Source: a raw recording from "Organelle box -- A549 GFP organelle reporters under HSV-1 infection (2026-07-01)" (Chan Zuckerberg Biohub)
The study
Live human lung adenocarcinoma cells (A549), each well carrying one GFP-tagged organelle marker, were left uninfected or given mCherry-tagged herpes simplex virus 1 (HSV-1) at MOI 3 and filmed on a spinning-disk confocal.

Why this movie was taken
It is one of 16 fields from infected well B5; nine uninfected fields come from well A5. The collection pairs organelle reporters with label-free phase, DNA and virus signals. Nobody chose this field for what it shows. Top left: GFP-G3BP1, a stress granule marker (maximum projection, which may not span the full cell depth). Top right: phase reconstructed from brightfield, one plane. Bottom left: the virus's mCherry, which fills infected cells, one plane. Bottom right: Hoechst (DNA), one plane. Seven frames, at 0, 3, 6, 9, 12, 15 and 18 h after virus was added; 0.351 µm per pixel. Contrast is fixed, with gamma 0.7; the brightest parts can saturate. Bleaching, drift and focus are uncorrected. Cells can move, divide or detach unseen between frames, and fields of one well may overlap.

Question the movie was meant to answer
No specific one is stated. Over 18 h, do the G3BP1 distribution, cell shape, mCherry signal or DNA staining change, and if so when and in which cells?

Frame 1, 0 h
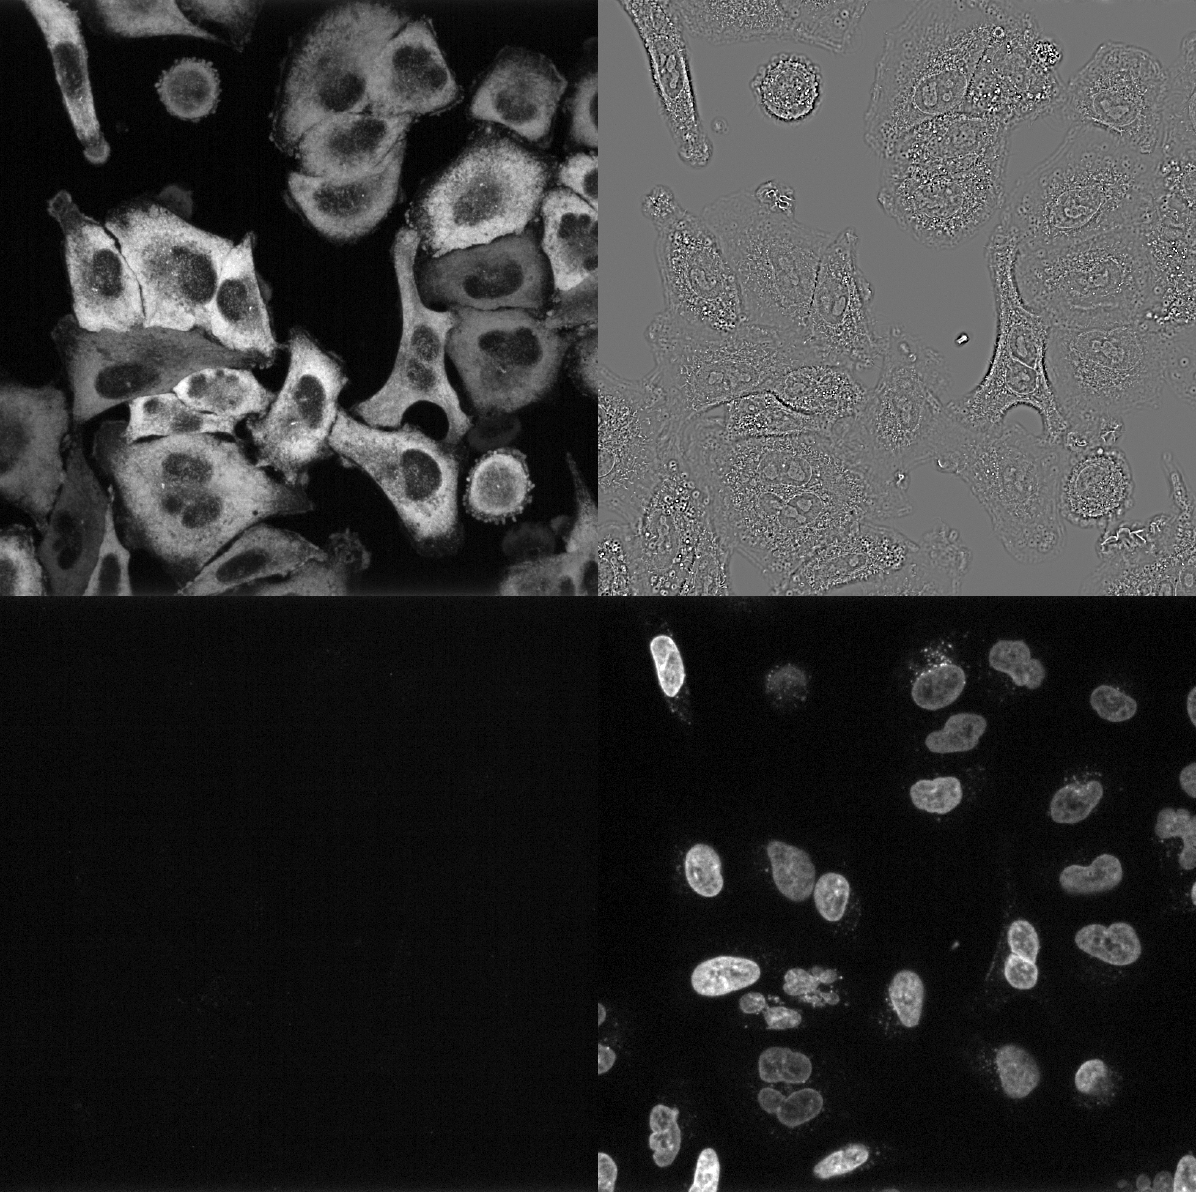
These A549 cells carry GFP-G3BP1, an RNA-binding protein that is normally dispersed through the cytoplasm. In other work, when stress kinases such as PKR phosphorylate eIF2α and translation stalls, G3BP1 condenses with the idle mRNA into stress granules. HSV-1 makes double-stranded RNA that can trigger PKR, but it also encodes countermeasures, including ICP34.5, Us11 and the RNase vhs. The experiment therefore asks whether G3BP1 condenses or stays dispersed as infection proceeds, with mCherry reporting viral gene expression and Hoechst the state of the nucleus.

At 0 h the cells show no detectable viral expression: mCherry is at background, as expected before virus has entered and its genes are expressed. G3BP1 is diffuse in the cytoplasm and low in nuclei, with only a few tiny puncta in some cells, so there is no widespread stress granule response. Its level differs severalfold between neighbours, probably from uneven reporter expression.

Most cells are spread and form loose patches. Two are round with spiky surfaces, perhaps loosely attached or near division, though Hoechst shows no clear mitotic chromosomes in its plane. Several cells already have lobed or multiple nuclei, so those shapes cannot later be credited to the virus.

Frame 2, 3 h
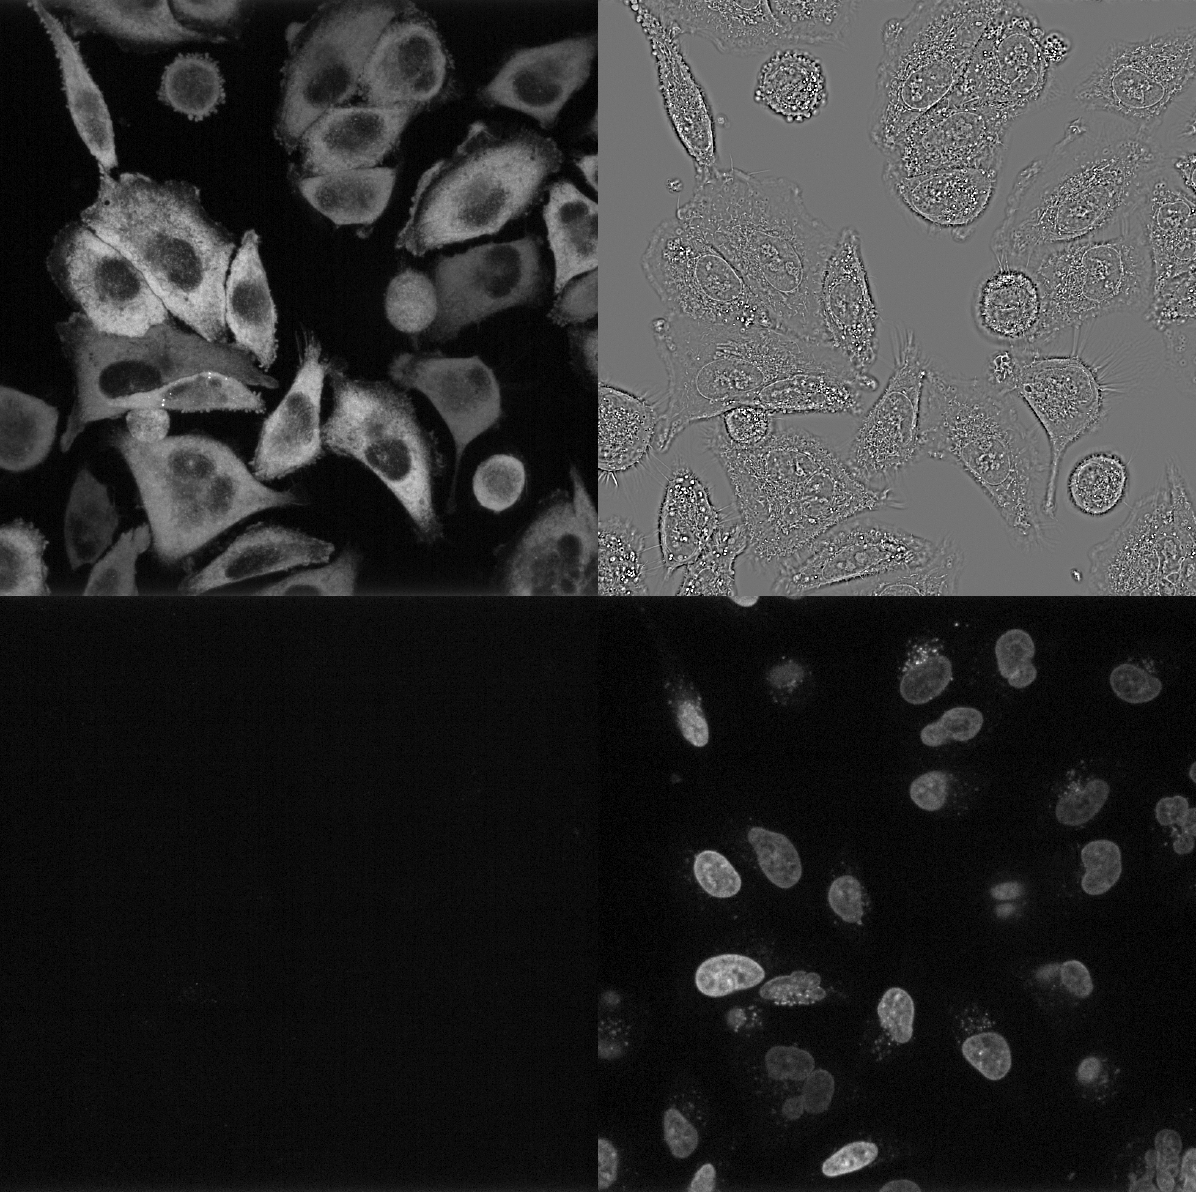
Many A549 cells are pulling in their edges and losing contact with neighbours, before any detectable viral expression: mCherry remains at background. The binucleate cell that stretched between two groups has probably become the round cell now beside its former neighbour, since that cell holds two small Hoechst bodies. Another cell has narrowed to a tapering tail, with thin retraction fibres marking its earlier adhesions, and one of the small paired cells has rounded. Cells now cover about 67% of the field, down from 73%, whereas two uninfected fields held steady or spread further. Early HSV-1 effects on actin and adhesion could therefore contribute, but the loss is still small, another infected field has not lost cover, and motility or handling stress is not excluded.

G3BP1 stays diffuse almost everywhere, so there is still no general stress granule response. The exception is the small cell with the lobed nucleus, where several brighter cytoplasmic puncta may be stress granules; nothing yet ties them to infection. Nuclei look less empty of G3BP1 in contracted cells, probably because thicker cytoplasm overlies them in the projection. G3BP1 has dimmed by about a fifth here but hardly at all in uninfected fields, so bleaching alone does not explain it; Hoechst also fades in uninfected cells.

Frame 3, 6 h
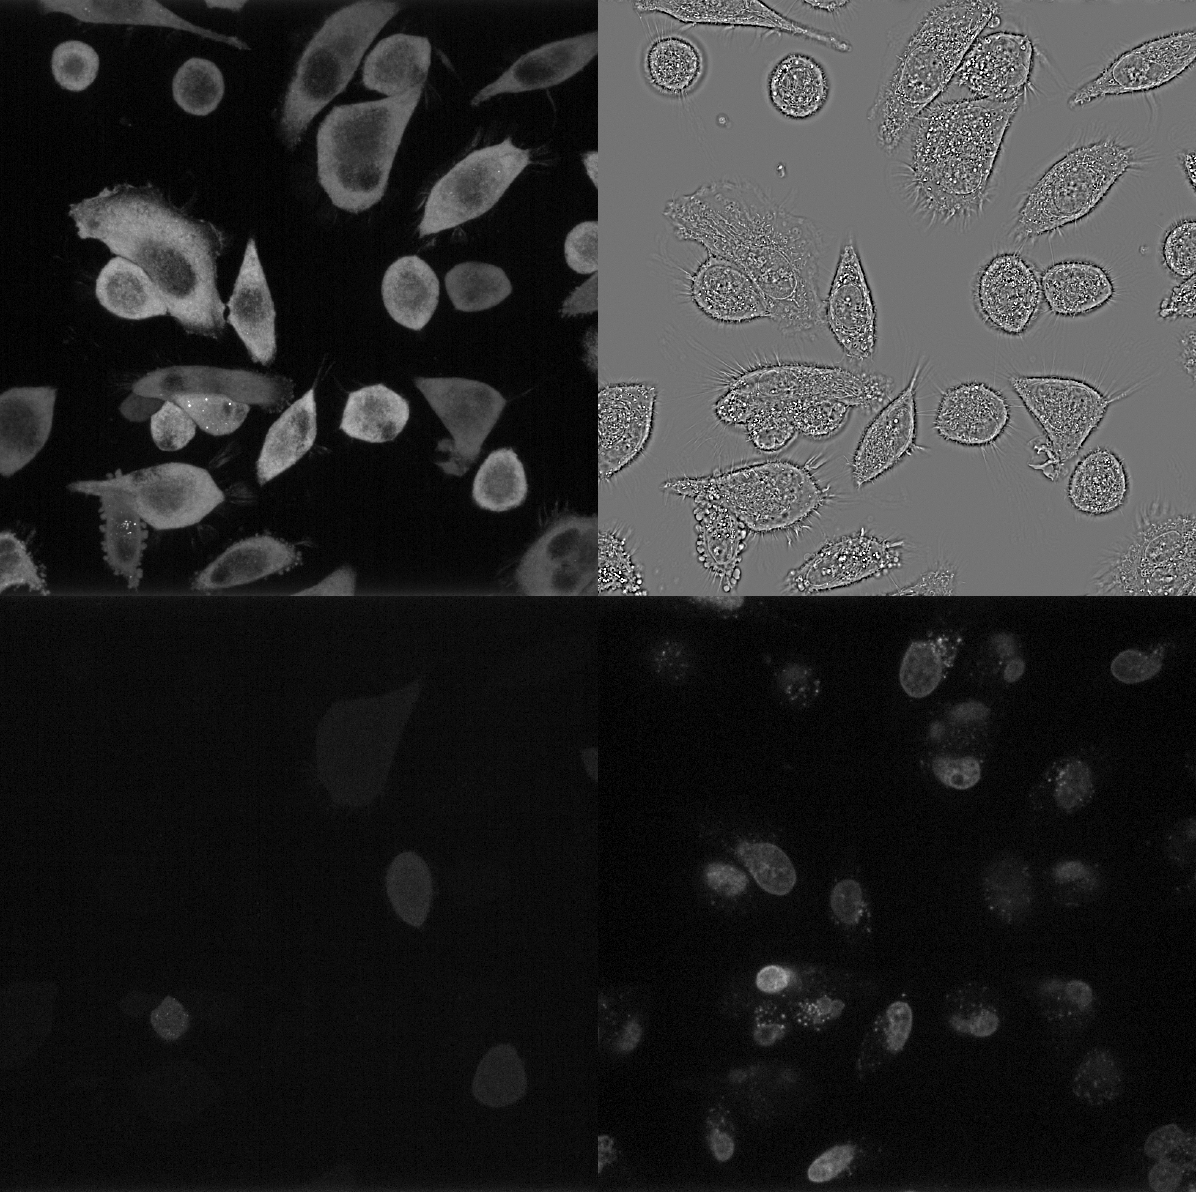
Viral gene expression is now detectable: mCherry is clearest in a small round cell, then in two larger rounded ones and a broad cell in the upper cluster, and is barely above background in several more. That broad cell lies where two G3BP1-filled neighbours were separated by a clear border at 3 h. It now has one outline, even mCherry and separate Hoechst bodies, so the two may have fused through viral glycoproteins, though overlap is not excluded. Its lower nucleus already contains a Hoechst-poor hole, perhaps an early replication compartment or an enlarged nucleolus.

Contraction has become nearly general. Cells round up or become spindle-shaped, leaving retraction fibres, and cover has dropped to about 48% of the field; uninfected cells keep spreading over the same hours. That points to an effect of the infected well, yet many contracting cells lack detectable mCherry, so shape change precedes or is independent of reporter detection. Several nuclei have probably blurred by rising out of the Hoechst plane.

The clearly mCherry-positive cells keep G3BP1 diffuse, consistent with viral suppression of stress granules, or with no trigger yet. Bright puncta persist in the lobed-nucleus cell, which has only the faintest mCherry, and now cluster in a blebbing neighbour with no clear signal. Early or abortive infection and unrelated stress all remain possible.

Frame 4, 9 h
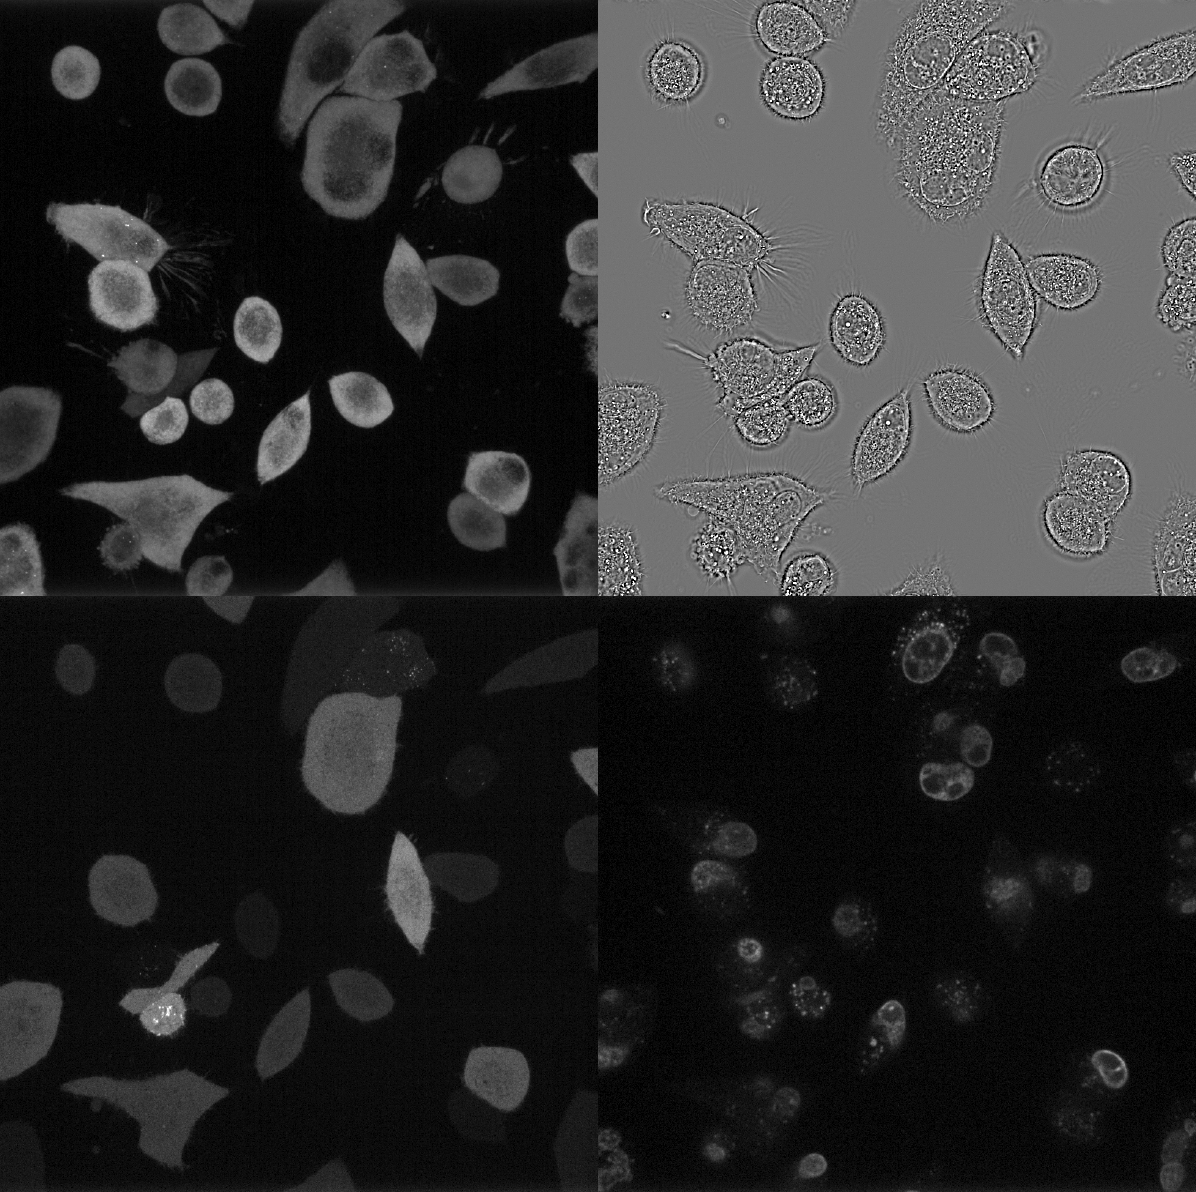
Viral gene expression has spread to most cells, but at very uneven levels. mCherry is strongest in the small round cell that was already positive at 6 h and in another early positive that has lengthened into a spindle; the probable fused cell is about half as bright, and other cells remain weak or negative, so entry or expression is probably not synchronous.

Hoechst-rimmed nuclei with darker interiors now appear in the fused cell, one strongly positive rounded cell and also the weakly positive long cell of the upper cluster. This is expected if viral replication compartments push host chromatin outward, and it does not simply follow the mCherry level. The fused cell's three Hoechst bodies within one evenly filled outline, matching the nuclei of both former neighbours, strengthen the fusion reading.

G3BP1 stays largely diffuse in strongly positive cells. The lobed-nucleus cell has lost its bright puncta as its mCherry rises from barely detectable to weak, which fits viral suppression, though stress could simply have resolved. Small puncta appear instead in a broad cell that has contracted onto retraction fibres and lacks clear mCherry; the blebbing cell, also without clear mCherry, has rounded and keeps only faint ones.

Shape change is not one-way: besides the new spindle, another positive cell has spread.

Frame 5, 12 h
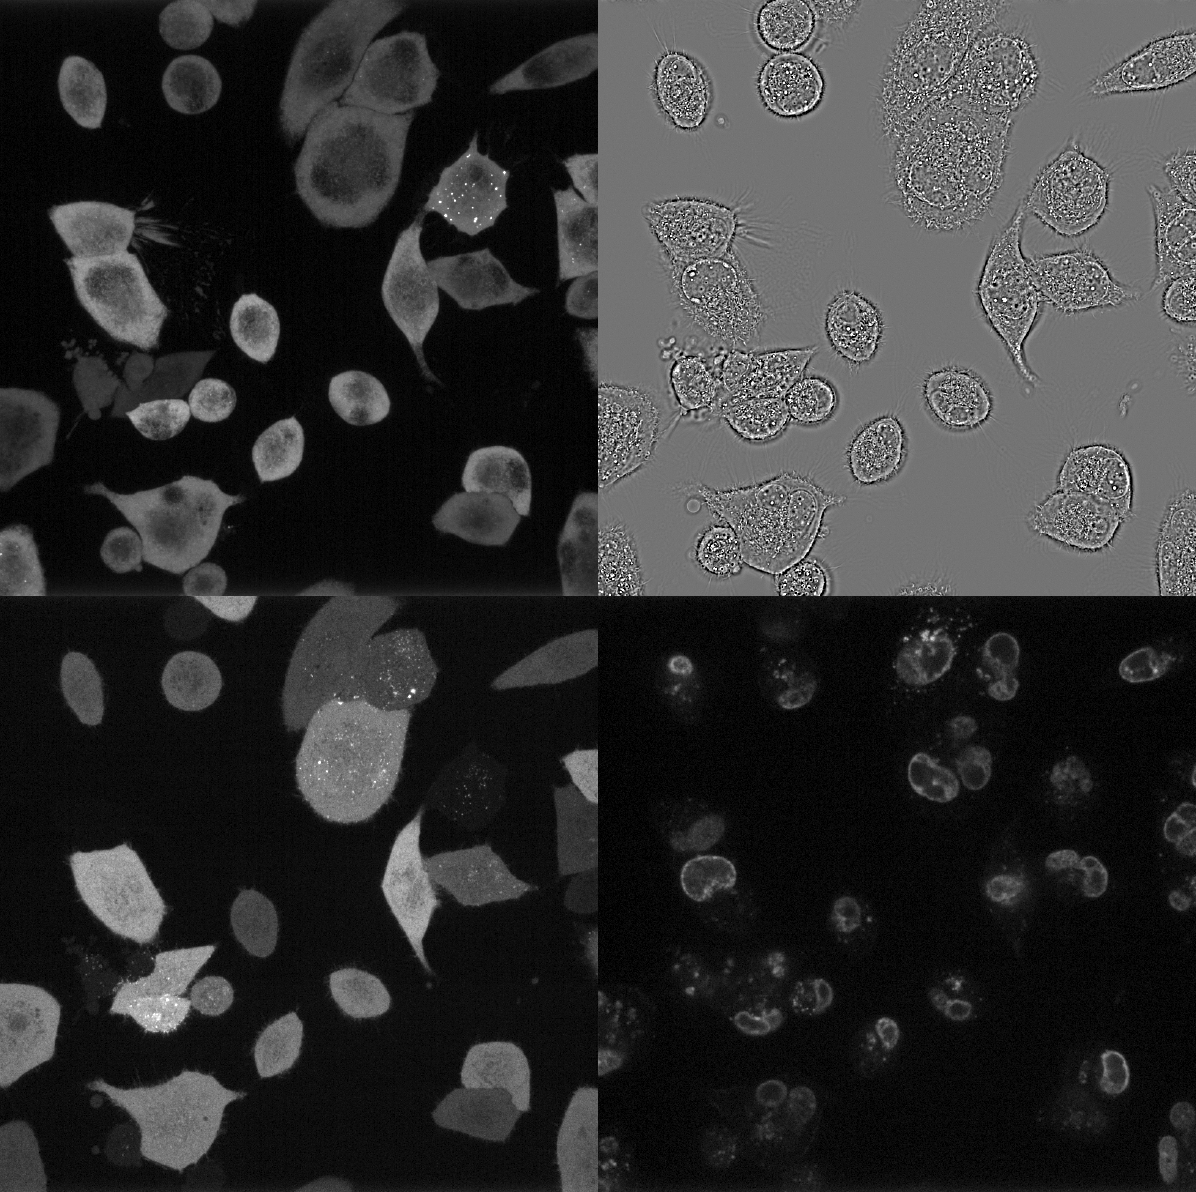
Viral expression is strengthening across most of the population: diffuse mCherry has risen in cells that were faint at 9 h, and more nuclei show Hoechst rims around dark interiors, probably as replication compartments push chromatin outward. The upper cluster keeps sharp steps in mCherry between the probable fused cell and its neighbours, so cytoplasm is not mixing further.

G3BP1 stays largely diffuse in strongly positive cells. The rounded cell near the spindle has re-spread and formed many bright G3BP1 puncta, probably stress granules, with only faint diffuse mCherry. This fits early or weak infection that has not blocked the response, or unrelated stress. Sparser, fainter puncta in a cell with intermediate mCherry show that expression does not exclude them completely. The cell on retraction fibres lost its puncta without gaining mCherry, so granule loss alone cannot be credited to viral suppression.

mCherry puncta have multiplied, even in weakly expressing cells; they may be lysosomal reporter or engulfed material. A G3BP1-poor, weakly positive cell has become two rounded, blebbing lobes, and its compact nucleus has given way to scattered Hoechst bodies; it may be dying or failing to divide.

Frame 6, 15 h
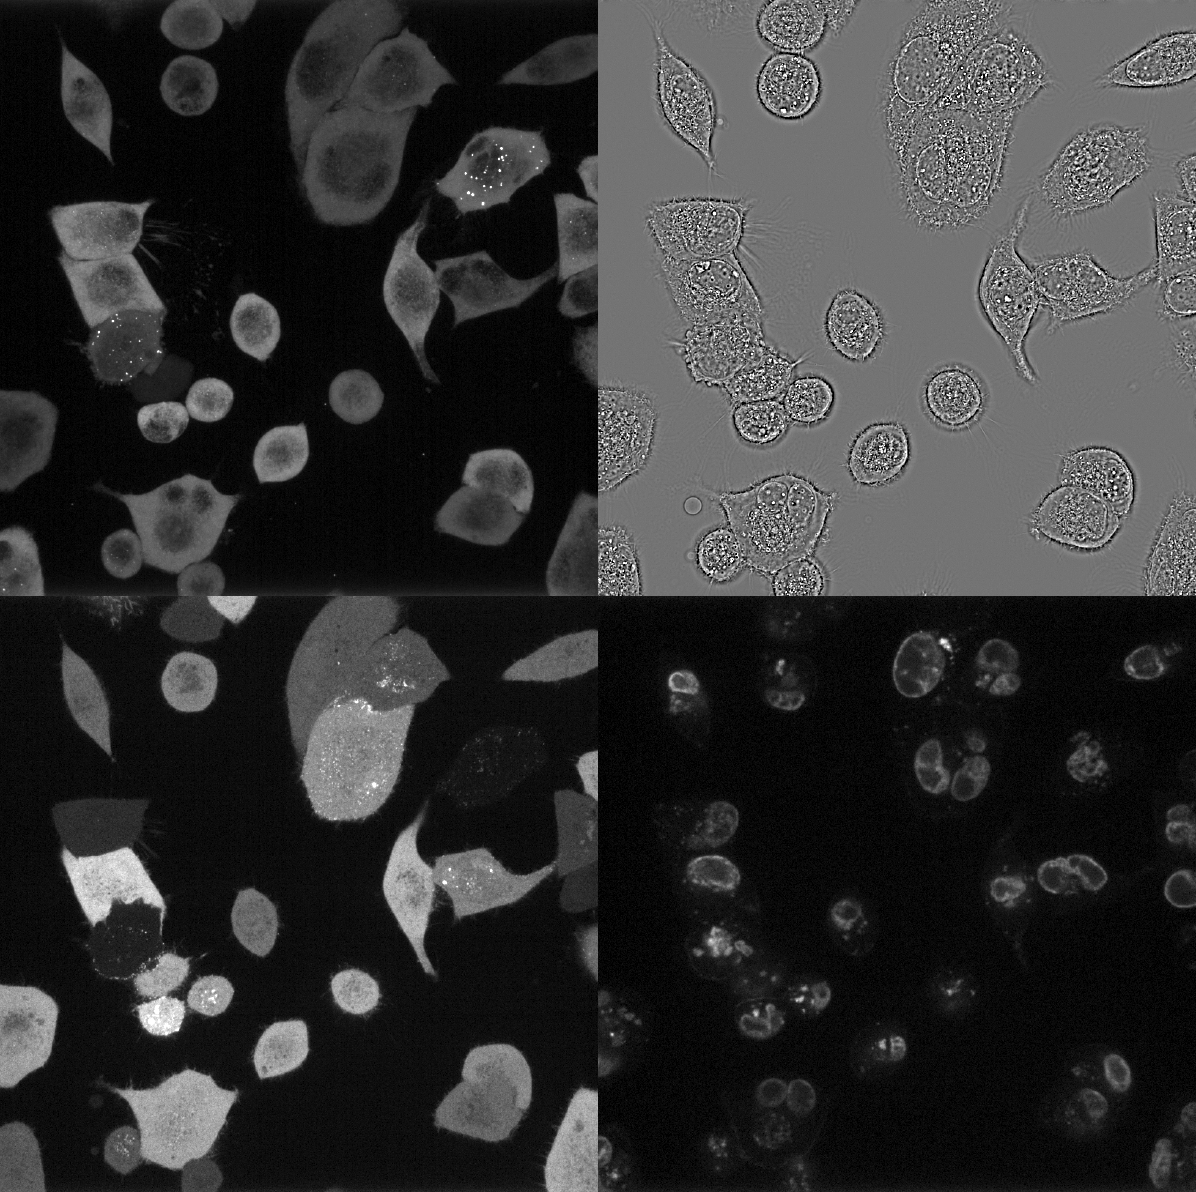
Infection keeps advancing cell by cell: the G3BP1-rich neighbour above a strongly positive cell has gone from no clear mCherry to weak, even signal, and several rounded cells have brightened. In the upper cluster, the long cell's nucleus, already rimmed at 9 h, now shows a smoother Hoechst rim around a paler interior, consistent with a growing replication compartment.

The blebbing cell that I suggested might be dying has probably re-spread instead, because a spread cell now fills its place against the strongly positive neighbour. It holds bright G3BP1 puncta, weak even mCherry, and a cluster of small, bright Hoechst bodies where it had one oval nucleus at 6 h, so the nucleus has fragmented or a division has failed. The granule-rich cell near the spindle also keeps its puncta and has moved away. Its faint mCherry has not risen while most cells brightened, so it seems stalled rather than merely late. Other strong expressers stay largely diffuse, which strengthens the inverse association without proving viral suppression.

mCherry puncta line these low-expressing cells' surfaces and contact edges, so some may be particles or debris taken from neighbours. Rounding remains reversible: one oval cell has become a spindle.

